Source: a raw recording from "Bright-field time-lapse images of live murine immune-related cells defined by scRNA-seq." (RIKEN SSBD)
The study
The depositors filmed single live mouse cells in bright field, isolated each with an automated cell picker and assigned its type by single-cell RNA sequencing. One set covers three cell lines (T cell, leukemia, hematopoietic progenitor); the other covers primary peripheral blood mononuclear cells (CD4+ T, CD8+ T and B cells).

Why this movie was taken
It is one of many in the collection, which pairs a cell's live appearance with its sequenced type; it was not chosen for any event. It shows one primary CD8+ T cell. Greyscale transmitted light, Nikon Ti2-E inverted microscope, 20x objective, one focal plane, no reporter: brightness is optical contrast and depends on focus. 30 frames, 1 min apart, 0 to 29 min; single panel, 32 x 32 µm. The 100 x 100 px frames were enlarged 4x (0.08 µm per pixel as shown), so fine detail is interpolated; contrast is fixed and no frames were dropped or averaged. The crop appears to be re-centred on the cell (inferred), so travel cannot be read. No treatment, stimulus or control is recorded; genotype is not given, and medium, temperature and substrate are unknown.

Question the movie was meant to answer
What do the outline, size, internal texture and optical contrast of this cell look like over 29 min, and do they change?

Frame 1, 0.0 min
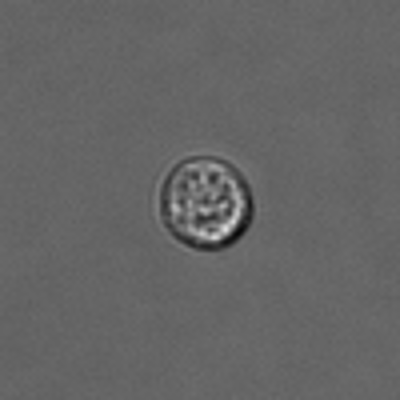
A single primary mouse CD8+ T cell sits at rest here, round and unpolarised, with no uropod, leading lamella or bleb at its edge. At about 7.5 µm across, it fits a small, unactivated lymphocyte; activated T cells are known to enlarge over a day or more, though size alone cannot establish its history.

In such cells the nucleus fills most of the volume, leaving a thin rim of cytoplasm that holds a few mitochondria, the centrosome and some vesicles. A cortex of actin and myosin under the membrane keeps the cell spherical in suspension. Chemokine or integrin signals normally break that symmetry within minutes, and antigen on a target cell directs the centrosome and lytic granules toward the contact. No such cue is recorded here, so the movie tests only how steady the cell's form is by itself.

The continuous, smooth outline and crisp contrast with the medium suggest an intact membrane and dense contents. The mottled interior probably combines clumped heterochromatin, typical of quiescent lymphocytes, with overlying organelles, but bright field cannot separate them. The heavier shadow along one side of the rim may reflect tilted illumination or focus rather than real cortical asymmetry.

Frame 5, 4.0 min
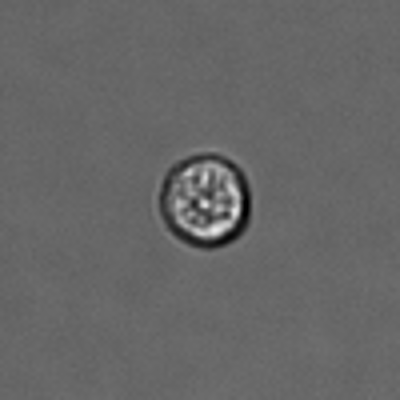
The T cell keeps its unpolarised form: its outline stays nearly circular and about 7.5 µm across, with no lasting protrusion, so its volume and cortical tension are probably steady. Inside, though, the mottled pattern is replaced almost entirely from one minute to the next, and no spot can be followed with confidence.

Chromatin in interphase nuclei generally shifts only a fraction of a micrometre in a minute, so wholesale nuclear remodelling is unlikely. A loosely held cell this size in a watery medium should turn by roughly 30 to 40° a minute through Brownian motion alone, enough to bring different chromatin and organelles into the focal plane. Organelle transport and small focus changes could add to this, and one-minute sampling cannot separate them.

The heavier rim shadow stays on much the same side while the interior changes, which favours tilted illumination over cortical asymmetry. The rim's darkening all round by 4 min is probably defocus, since the cell did not measurably shrink.

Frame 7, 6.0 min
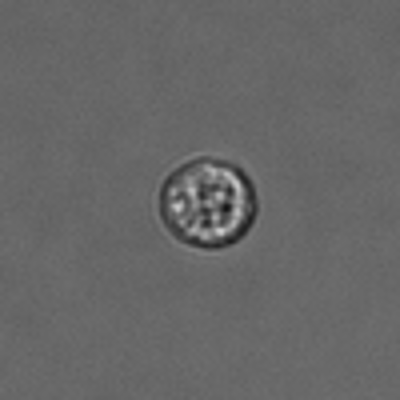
The T cell still shows no polarity, but its outline is slightly less circular. It goes from about 7.4 by 7.7 µm to 7.9 by 7.5 µm, with a faintly angular edge and no protrusion. The projected area differs by only a few percent, within measurement error, so swelling is not supported. A slightly non-spherical cell turning, or a small cortical relaxation, could produce this.

The interior is again replaced at each minute. By 6 min a coarse, dark-spotted region fills most of the cell, beside a narrower zone holding a bright spot within a curved line. This may be the eccentric nucleus seen side-on, with organelles gathered in the thicker cytoplasm beside it, where lymphocytes commonly keep their centrosome and Golgi. Without a nuclear marker, and in a single frame, that is a guess, but rotation would explain such a view appearing so quickly.

The rim lightens again without the cell expanding appreciably, which supports defocus as the cause of its earlier darkening.

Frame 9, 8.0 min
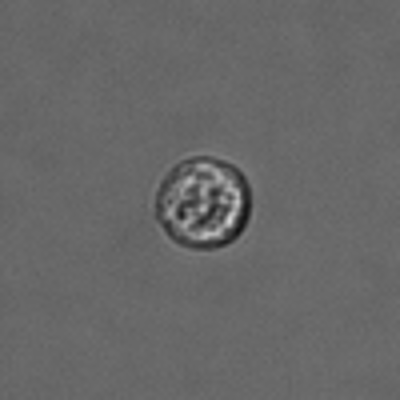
The T cell remains unpolarised and returns to a nearly circular outline, about 7.4 by 7.7 µm at 7 min and 7.7 by 7.6 µm at 8 min. The long axis seen at 6 min did not last, so that shape was not the start of polarisation. A slightly uneven cell turning, or small fluctuations in cortical tension, would explain it.

At 8 min the edge opposite the heavier rim shadow carries a shallow bulge beside a small notch, only a few tenths of a micrometre deep. It could be a minor membrane fold or cortical ruffle brought into profile, but in one frame near the resolution limit it is not evidence of a bleb or lamella.

The side zone with its bright spot and curved line is gone by 7 min, and by 8 min dark, branching patches occupy the centre. This fits a changing view of clumped chromatin and organelles, but leaves the eccentric-nucleus reading unconfirmed.

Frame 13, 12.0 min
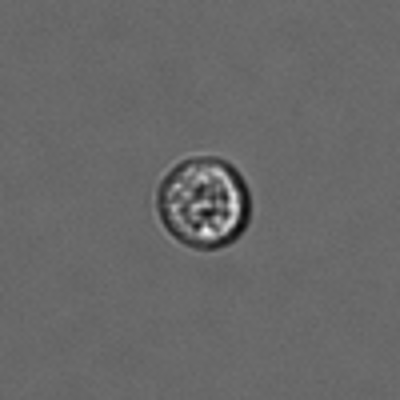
The T cell stays round and unpolarised, about 7.6 µm across at 12 min, so nothing yet suggests swelling, spreading or a commitment to migrate. The small notch and bulge seen at 8 min are gone by 9 min. At 11 min another shallow bulge, with a thinner rim and a bright patch beneath it, appears elsewhere on the edge, and it has flattened by 12 min.

These brief irregularities could be one uneven patch of surface turning in and out of profile, or separate small ruffles that the actomyosin cortex pulls back. A growing lamella or uropod would be expected to persist or enlarge from frame to frame, and neither bulge does.

The interior is still rearranged every minute. At 12 min coarse dark patches lie off-centre beside a finer-grained zone, which could again be an eccentric nucleus next to organelle-rich cytoplasm, but the arrangement is no more than a single view. The rim's thickening at 10 min and thinning at 11 min, without a matching size change, again fits defocus.

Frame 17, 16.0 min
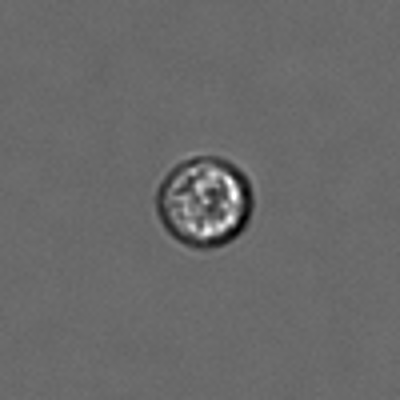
The T cell keeps its resting form for another four minutes, though at 16 min it is slightly oblong, about 8.0 by 7.5 µm, with a faint point of about 0.2 µm at one end and no lasting protrusion. Its projected area stays within about 3% of the 12 min value. A steady size and crisp contrast argue against the progressive shrinkage and blebbing typical of apoptosis, or the swelling and fading of a cell whose membrane has failed. The cell is probably holding its volume by balancing ion pumping against leak, though this movie cannot measure that.

The interior still changes at each minute. The off-centre coarse patches of 12 min are not kept, so they add no support for an eccentric nucleus. Bright spots ring the inside of the rim at 14 min, when the rim is also thickest, so refraction at a different focus is likelier than organelles moving to the cortex. The dark streak near the edge at 16 min is so far a single view. Passive turning would continue even in an inactive cell, so these changes alone do not show active transport.

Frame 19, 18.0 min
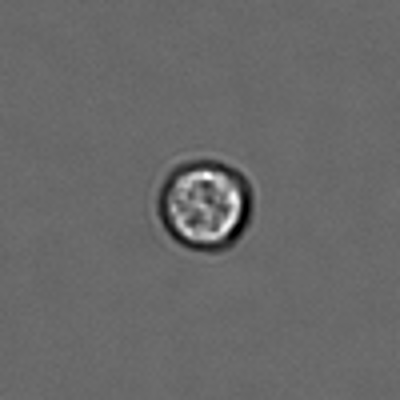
The T cell briefly shows a small surface projection at 17 min, then no longer shows it at 18 min, so it still has no lasting polarity. The projection lies well away from the heavier rim shadow, more than a quarter turn around the edge from it, extends only about 0.3 µm, and looks paler than the rim, as a thin fold or bump with little dense content would.

It could be a ruffle, a cluster of microvilli or a tiny bleb. In other cells, blebs typically swell within tens of seconds and are pulled back by actomyosin over a minute or two (PMC4632591), which would fit, but rotation out of profile would look the same. Slight shoulders elsewhere on the edge at 18 min suggest that the surface is uneven rather than that one site is growing.

The cell stays about 7.5 µm across. The dark streak of 16 min is gone by 17 min, and the thick rim with a bright inner band at 18 min recalls 14 min, again favouring defocus.

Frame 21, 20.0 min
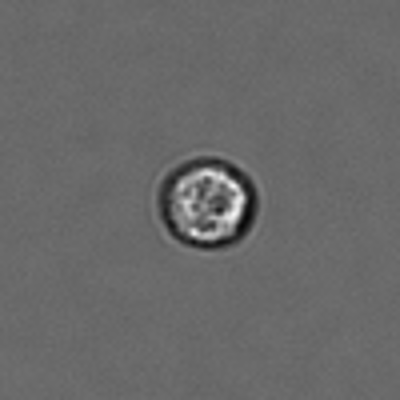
The T cell stays unpolarised, with small departures from roundness that do not build on one another. At 19 min its edge is faintly scalloped, with shallow nicks and shoulders at several places, and by 20 min the outline is smooth again. Resting lymphocytes are known to carry short microvilli and membrane folds, so different parts of such a surface coming into profile could explain this, as could brief cortical ruffling.

At 20 min the cell measures about 7.9 by 7.5 µm, against 7.5 by 7.5 µm at 19 min. This resembles the 6 min shape, and the thicker rim makes the edge less certain, so a slightly oblong cell turning is likelier than swelling.

Curved bands inside the cell at 19 min give way to several separate dark spots at 20 min, the largest off-centre. Mouse nuclei typically gather heterochromatin into a few compact chromocentres, which could look like this, but vesicles or mitochondria could too.

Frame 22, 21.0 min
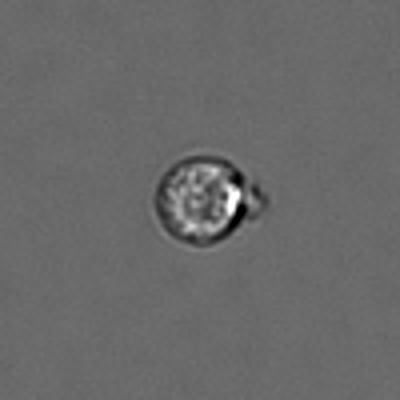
The T cell now carries a distinct pale lobe on one side, its first clear departure from a round form. The lobe reaches about 1.8 µm beyond the edge and is about 3 µm wide, far larger than the earlier ruffles, and it was absent at 20 min.

The rim is interrupted at its base, with heavy dark margins either side and a very bright patch just inside, which suggests a neck joining lobe and cell body. A bleb is the likeliest reading: the membrane tears loose from, or the cortex weakens under, a small patch, and internal pressure pushes dilute cytoplasm out. In other cells this takes well under a minute. Such a lobe would hold only a few percent of the cell's volume, so the body, still about 7.3 µm across, need not visibly shrink.

A platelet or cell fragment touching the cell could look similar, and rotation could have revealed an existing lobe. One frame does not establish apoptosis or polarisation; retraction, persistence or further lobes would help separate these.

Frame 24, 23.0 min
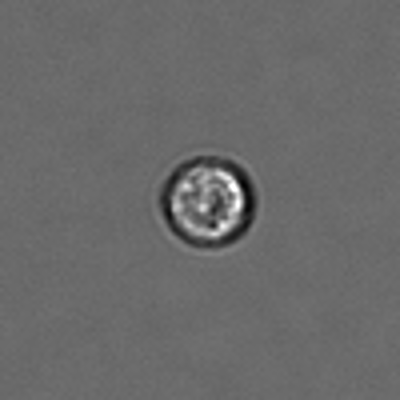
The T cell loses its pale lobe within a minute and regains a rounded outline, about 7.9 by 7.6 µm at 22 min and slightly oblong, about 8.0 by 7.5 µm, at 23 min. Retraction of a bleb is a good candidate: in other cells, actin reassembles under the bare membrane and myosin pulls it back, typically over a minute or two (PMC4632591), so this would be fairly quick.

At 22 min the rim is faint and broken along a short stretch about 50° around the edge from the lobe's site; by 23 min the rim is continuous. That stretch could be the remnant of the lobe carried round as the cell turned, with the cortex then closing over it, but a separate fold would look similar.

A turn of roughly 50° out of the image plane could also hide an intact lobe above or below the body, and a loose fragment could have drifted out of view. The absence of further lobes, shrinkage or fading does not suggest apoptosis so far, and the lobe did not become a uropod or lamella.

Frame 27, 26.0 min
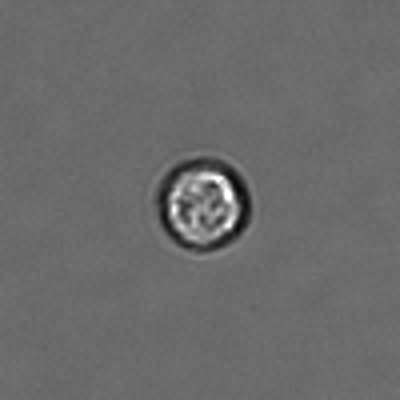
The T cell is back in its resting form, and the pale lobe of 21 min has not returned, so the cell has now been without it in five successive frames. A persistent lobe on a cell turning tens of degrees a minute would probably have come back into profile by now, so the hidden-lobe explanation weakens. Retraction by the actomyosin cortex, or loss of a fragment, fits better, though successive orientations are not independent and neither process was seen.

The cell measures about 7.8 by 7.6 µm at 24 min and 7.6 by 7.7 µm at 26 min, with no further large lobes, which suggests that the cortex and volume control are intact. At 25 min the edge is faintly angular, and at 26 min a tiny nub appears on one side; both resemble the earlier passing surface folds.

The beaded bright ring and thick rim at 24 min again fit defocus. The separate dark patches at 26 min could be chromocentres, but they do not match those at 25 min.

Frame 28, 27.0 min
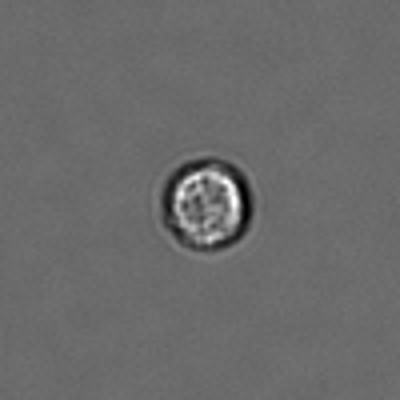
The T cell stays unpolarised, but a short stretch of its surface is now uneven: a small pale shoulder sits beside a shallow notch and a slightly flattened edge. The relief is only a few tenths of a micrometre at most, much smaller than the 21 min lobe, so a membrane fold, ruffle or very small bleb is likelier than a new large bleb. It lies roughly 30° around the edge from the nub of 26 min, so a single fold carried round by passive turning could explain both, though two separate ruffles would look the same.

It lies at almost the same bearing as the irregularities at 8 and 17 min, within about 15°. A freely turning cell would not be expected to bring one patch back to the same place, so either the cell turns less than a free sphere would or the match is chance. Three sightings, with others elsewhere as at 11 min, are not good evidence for a fixed active site. The rim shadow does not explain the match, because its heavier side has moved since 17 min while the bearing of the folds has not.

The cell measures about 7.4 by 7.6 µm, unchanged within error. Several small dark spots replace the coarser patches of 26 min, which still fits a different optical section through chromatin and organelles.

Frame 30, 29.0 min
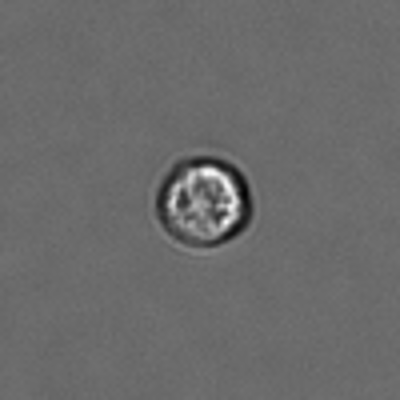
The T cell ends the movie as it began, small and unpolarised. The shoulder and notch of 27 min are gone by 28 min, when the outline is almost circular, about 7.6 µm across. Beneath that stretch the rim is now paler and the bright inner band is missing, as a fold turning toward or away from the viewer, or one being absorbed, might look. At 29 min the rim is continuous and the edge faintly angular, about 7.9 by 7.4 µm, again without a protrusion.

Inside, coarse dark patches replace the finer texture of 28 min, still without a traceable structure.

Over 29 min, then, the cell kept its size and roundness apart from small passing folds and the single lobe at 21 min, probably a bleb that retracted. Its rim did not stay the same: it averages about 40% darker in the last ten minutes than in the first ten, with the diameter unchanged to about 1%. A slow drift in focus explains this more easily than a denser cortex. The steady size suggests an intact membrane and cortex, and no sustained response to a polarising cue. Passive turning and focus changes could explain most of the changing texture, so the movie cannot show how active the interior was.

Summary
A quiescent CD8+ T cell is a small sphere, mostly nucleus, rounded by its actomyosin cortex and held at steady volume by ion pumping balanced against leak. Chemokine, integrin or antigen signals would normally break that symmetry; none is recorded here.

The cell stayed unpolarised from 0 to 29 min. Its mean diameter was 7.6 to 7.9 µm, with no drift beyond about 1%; its width in any one direction ranged from about 7.3 to 8.2 µm, most oblong at 6 and 20 min. Shallow surface irregularities came and went, as at 8, 11, 17, 19 and 27 min, probably membrane folds or small ruffles. The one large departure was a pale lobe at 21 min, absent at 20 and 22 min. It was probably a bleb, cytoplasm pushed out where membrane and cortex briefly separated, then pulled back, although neither growth nor retraction was seen. In other cells blebs grow in 10 to 30 s and retract over 1 to 2 min (PMC4632591), which fits.

The internal mottling, probably heterochromatin and organelles, was replaced almost every minute. Turning within the image plane alone would have left a matching pattern, and none was found; turning out of that plane, focus shifts and internal movement all remain possible. Nothing resembled progressive apoptosis, swelling, spreading or a sustained response to a cue.

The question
The movie answers this partly. Outline and size are answered well: the cell is nearly circular, about 7.5 to 7.8 µm across and stable within a few percent (compare 0, 8, 18, 23 and 29 min), apart from passing folds and the lobe at 21 min. Texture is mottled and clearly changes, but no structure can be followed, so the cause stays open. Contrast does change: the rim averages about 40% darker in the last ten minutes than in the first ten. Without a matching size change, defocus is the likelier explanation, though a change in cell height or refractive index is not excluded. The rim's heavier shadow held one side for about 20 min, then weakened and shifted by roughly 45°, so fixed tilted illumination cannot be its whole cause. One cell cannot define the CD8+ type: of two other CD8+ cells in the collection, one also stayed round, while the other repeatedly elongated and put out lobes.

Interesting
1. The 21 min lobe, about 1.7 µm long, may be a spontaneous bleb, meaning a cortex that fails locally and repairs itself. I am moderately confident; an attached platelet, a shed fragment or rotation could mimic it. The other, active CD8+ cell forms lobes that are gone a minute later, which makes an origin in the cell itself more plausible, though some of those look like parts of a motile cell. Imaging every second with membrane and F-actin labels, with and without blebbistatin, would show whether cortex reassembles and myosin retracts it.

2. The interior loses its pattern within a minute. This could be passive rotation out of the image plane, organelle transport or both; rotation is plausible, but its share is unknown. Rapid three-dimensional imaging with nuclear and mitochondrial labels, with fixed cells as a passive control, would separate whole-cell turning from internal movement.

3. Small surface irregularities recur without growing. They may be resting microvilli or folds turning through profile, or active ruffles; I cannot tell which. Those at 8, 17 and 27 min lay within about 15° of one bearing although the rim shadow had moved, while the one at 11 min lay elsewhere. This could be chance, or the cell may turn less freely than assumed. Membrane-labelled cells held still, with and without an actin inhibitor, would test this.

